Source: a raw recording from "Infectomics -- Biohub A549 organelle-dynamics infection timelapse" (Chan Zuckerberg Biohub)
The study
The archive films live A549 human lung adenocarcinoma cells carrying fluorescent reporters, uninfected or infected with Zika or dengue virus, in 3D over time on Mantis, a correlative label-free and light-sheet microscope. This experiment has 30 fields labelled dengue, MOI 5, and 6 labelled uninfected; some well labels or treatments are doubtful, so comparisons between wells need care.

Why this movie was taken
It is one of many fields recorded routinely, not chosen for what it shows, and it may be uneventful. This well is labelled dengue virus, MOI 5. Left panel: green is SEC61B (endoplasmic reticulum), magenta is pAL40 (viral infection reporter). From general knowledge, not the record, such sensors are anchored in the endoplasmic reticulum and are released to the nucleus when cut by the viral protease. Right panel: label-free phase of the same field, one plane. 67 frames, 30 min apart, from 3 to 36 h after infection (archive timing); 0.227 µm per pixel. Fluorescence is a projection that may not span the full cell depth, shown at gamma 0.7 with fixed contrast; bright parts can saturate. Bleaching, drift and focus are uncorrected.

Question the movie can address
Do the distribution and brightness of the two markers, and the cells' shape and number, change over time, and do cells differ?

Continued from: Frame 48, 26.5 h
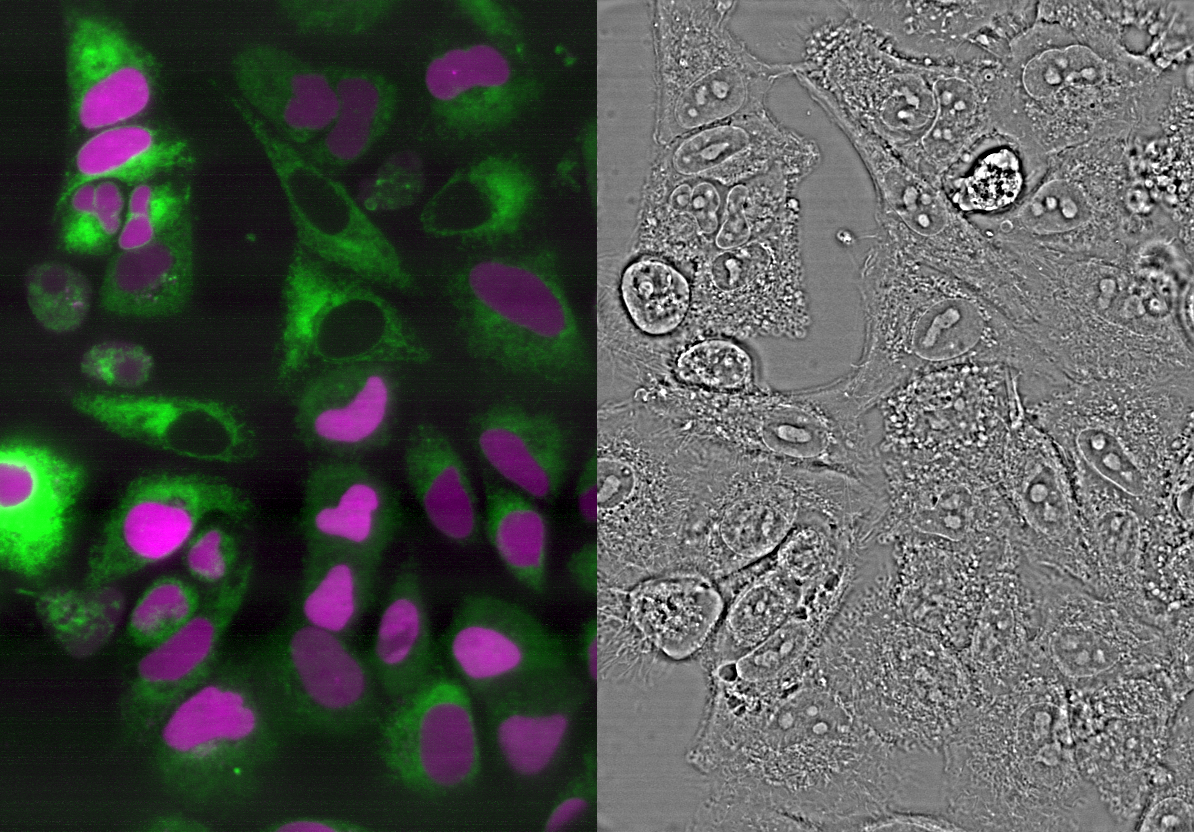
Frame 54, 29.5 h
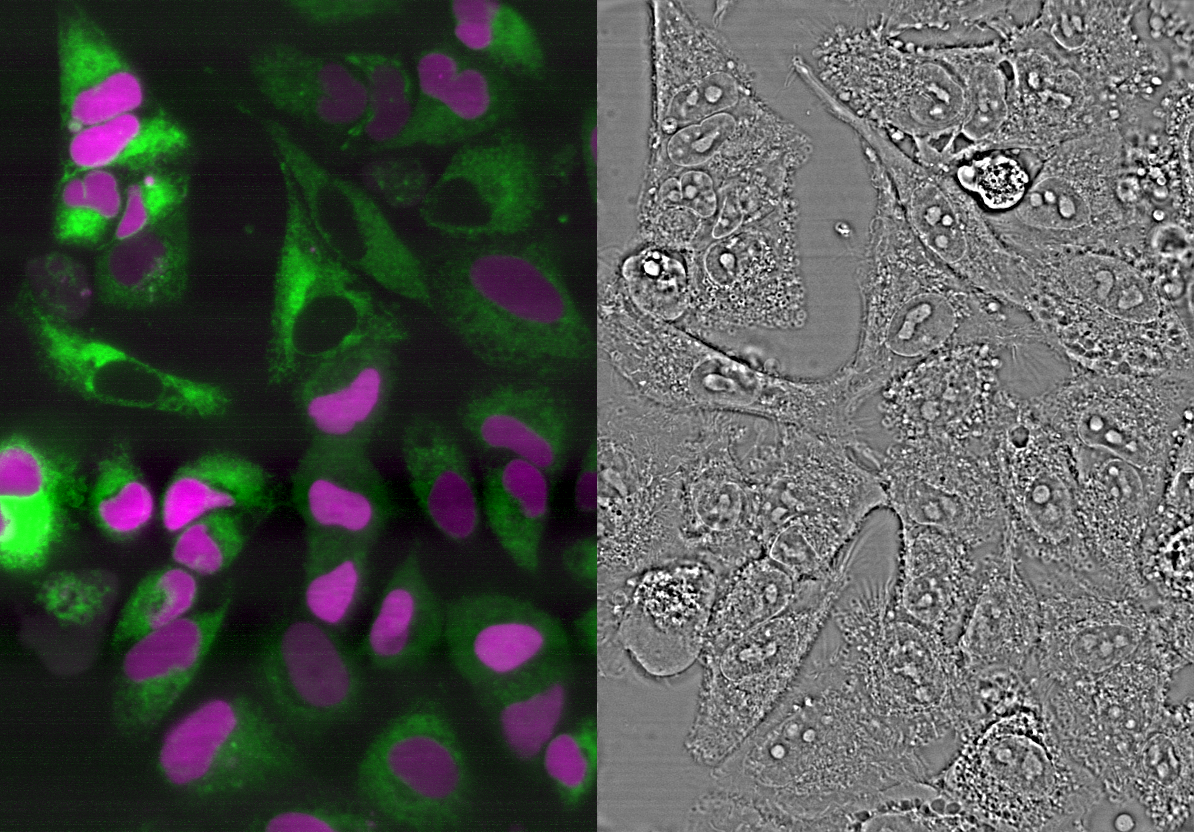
Release of pAL40 still does not block division. The left cluster's brightest cell rounds by 27 h, and its reporter floods into an ER-poor rim around a central body. By 27.5 h it is two daughters, one trailing a protrusion rich in pAL40 but poor in SEC61B. Nuclear reporter is back by 28 h and strengthens through 29.5 h, repeating the earlier re-import. One of these daughters and one from the 26 h division have curved nuclei cupped around SEC61B-rich cytoplasm. Recent mitosis could shape them, although in other work flaviviruses also concentrate ER beside the nucleus (PMC10754076).

The corpses keep failing. The smaller one below the island swells, loses most SEC61B by 28 h while pAL40 haze remains, and is gone by 29 h, probably detached. The lobed corpse inflates a smooth, organelle-poor balloon with faint pAL40, supporting terminal lysis. A low-pAL40 cell with a dark nucleus occupies the vacated space, while a cleft opens between the left cluster and the central column.

A new wave of vacuolation starts: clusters of vacuoles appear by 29 h in the lowest labelled cell of the sheet and by 29.5 h in a labelled cell of the right-hand group.

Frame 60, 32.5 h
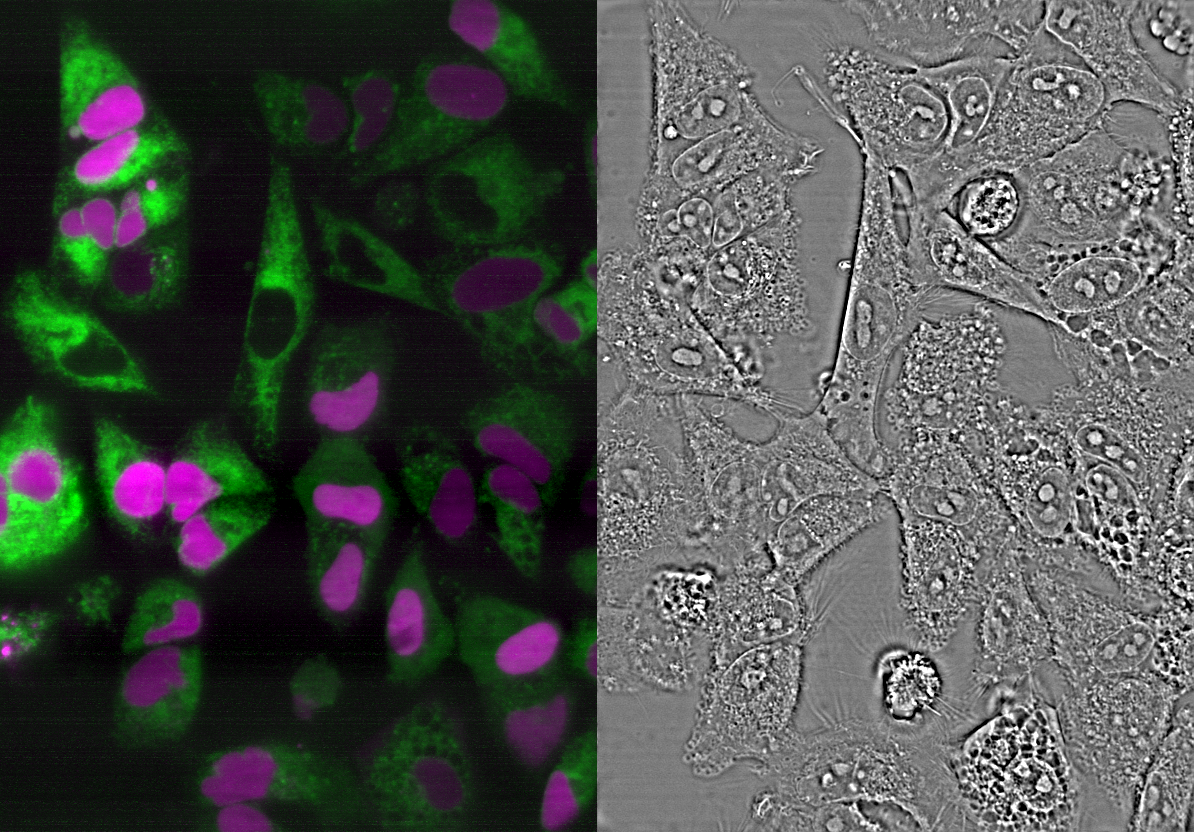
Cell damage now overtakes division: no clear new mitosis is seen, while large vacuoles build up in several cells with labelled nuclei. In the worst affected, at the bottom of the sheet, phase-visible vacuoles enlarge and SEC61B thins to a honeycomb around dark lumens by 32.5 h, while its nuclear pAL40 falls by about half. In the right-hand group, one cell's vacuoles multiply and a second cell follows from about 30.5 h. These could be swollen ER, as in the paraptosis-like death described for Zika (PMC6971992), or endosomal vacuoles displacing ER; SEC61B does not decide.

The undivided member of the original trio dies between the cleft and this vacuolated cell, some 23 h after it released pAL40. Its nucleus, already much dimmer than at 18.5 h, is intact at 31 h, but by 31.5 h it has rounded and lost nuclear pAL40; it then blebs and shrinks to a compact remnant, suggesting apoptosis. It shows no obvious vacuoles now, though it carried some at 22.5 to 24 h. The lobed corpse loses its balloon by 30.5 h, probably through rupture or detachment.

Survivors remodel the edge: one of the low-pAL40 cells narrows into a spindle along the gap, its nucleus still free of pAL40.

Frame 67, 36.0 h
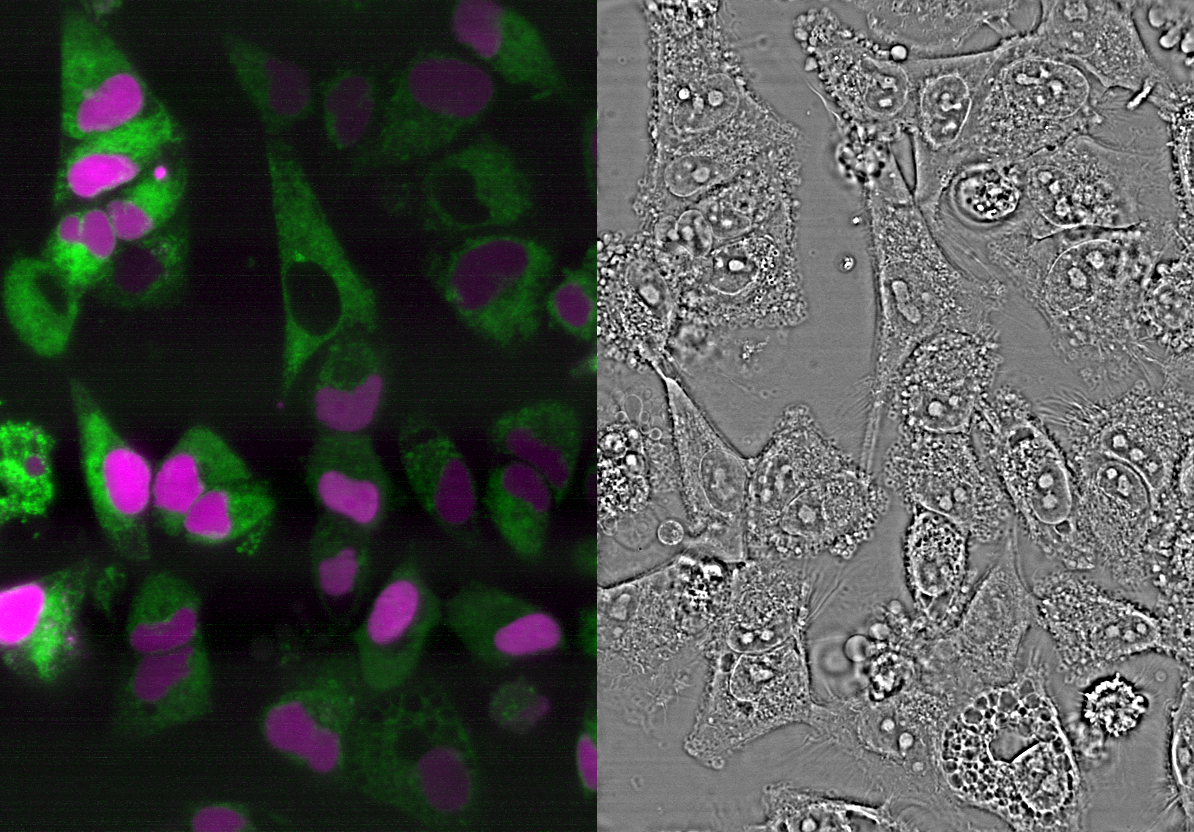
Death now dominates, with no clear new division. In the lowest cell of the central column, a daughter of the 24 h division, pAL40 floods the contracting cytoplasm at 34 h. By 35 h that haze is lost and one shrunken nucleus remains in a thinned ER, so the barriers probably failed without mitosis; its sister stays intact. A daughter of the 16.5 h division, on the right, likewise becomes refractile by 35.5 h and a remnant by 36 h while its sister survives. Cells that shared a parent, and so probably a similar start of infection, thus part ways. The large SEC61B-rich cell at the left edge, with nuclear pAL40, breaks into a vesiculated mass by 34.5 h. The small cell beside the spindle collapses by 35.5 h despite a dark nucleus: either low pAL40 hid its infection, or dying does not require detectable release.

Vacuolation is not uniformly terminal. The bottom cell's vacuoles enlarge around its still visible nucleus, but those in the right-hand group largely vanish by about 34 h. The brightest nuclei persist, so reporter level does not predict death; without viral staining or a matched control, dengue remains a likely but unproven cause.

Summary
Dengue makes its proteins at the ER, where its protease can cut an ER-anchored sensor. At 3 h most A549 cells hold pAL40 over their SEC61B-labelled ER, with darker nuclei. From 8.5 to 9.5 h the lower trio shifts pAL40 into intact nuclei while cytoplasmic signal and puncta fade. Other cells follow at different times, and by 15.5 h many nuclei are labelled. Protease cleavage is the likeliest cause, though no viral marker confirms it: a similar sensor begins entering nuclei about 8 h after dengue infection and not in mock-infected cells (PMC9640912).

Release does not stop the cell cycle. Between about 15.5 and 28 h, released cells enter mitosis, flood their cytoplasm with pAL40, and regain it in daughter nuclei within about an hour, as expected of a soluble, imported fragment. Motility and edge remodelling also continue.

Deaths occur from about 14.5 h, include labelled cells probably from 21 h and clearly from 24.5–25 h, and dominate after about 31 h, by blebbing, swelling or vacuolation. Many labelled cells are still alive at 36 h, and a few low-pAL40 cells keep dark nuclei.

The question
The movie answers this partly. pAL40 distribution clearly changes, from cytoplasmic at 3 h to mostly nuclear by 15.5 and 24 h, with large differences between cells in timing and degree. In the trio the total signal stays nearly constant from 8.5 to 11 h, so it is redistributed, not newly made. A field of another dengue-labelled well (D4) shows similar release by 12.5–15.5 h, whereas one in D2, which may be uninfected, keeps dark nuclei to 36 h, so imaging and culture alone do not force release. SEC61B stays in ER and nuclear rims in healthy cells, but thins or fragments in dying ones. Its overall brightness cannot be judged reliably, because of saturation, bleaching and depth. Cells round at division and vacuolate or bleb at death. Divisions and immigration add cells while deaths remove them, so without counts the net number is unclear. Dengue as the cause remains unproven without viral staining or a matched control.

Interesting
1. Cells divide after releasing pAL40 (15.5–17 h, 23–24.5 h, 25.5–28 h), so infected cells may pass viral replication sites to their daughters. The divisions are certain, infection is likely. Test: track lineages, then stain for NS3 and double-stranded RNA.

2. Nuclear pAL40 level does not predict death, and sisters can differ. Bright nuclei persist to 36 h while a dark-nucleus cell collapses by 35.5 h; one daughter each of the 16.5 h and 24 h divisions dies at 34–36 h while its sister survives. Sensor expression may mask viral load, or death may follow host stress or chance differences at division. Confidence is moderate, from one field. Test: normalise pAL40 to a co-expressed uncleavable reporter, add a caspase sensor, and compare uninfected wells and a protease inhibitor.

3. Large vacuoles come in two waves in labelled cells. From 21.5 to 24.5 h they fill the tapered edge cell, which then dies, and ring a trio nucleus, where they clear by 25 h. From 29 h they displace SEC61B in the bottom cell and the right-hand group, where they largely vanish by about 34 h. They may be a recoverable endosomal or ER-swelling response. Their presence is clear; their origin and recovery are less certain, since focus could contribute. Test: image ER-lumen and endosomal markers in full depth, with correlative electron microscopy.

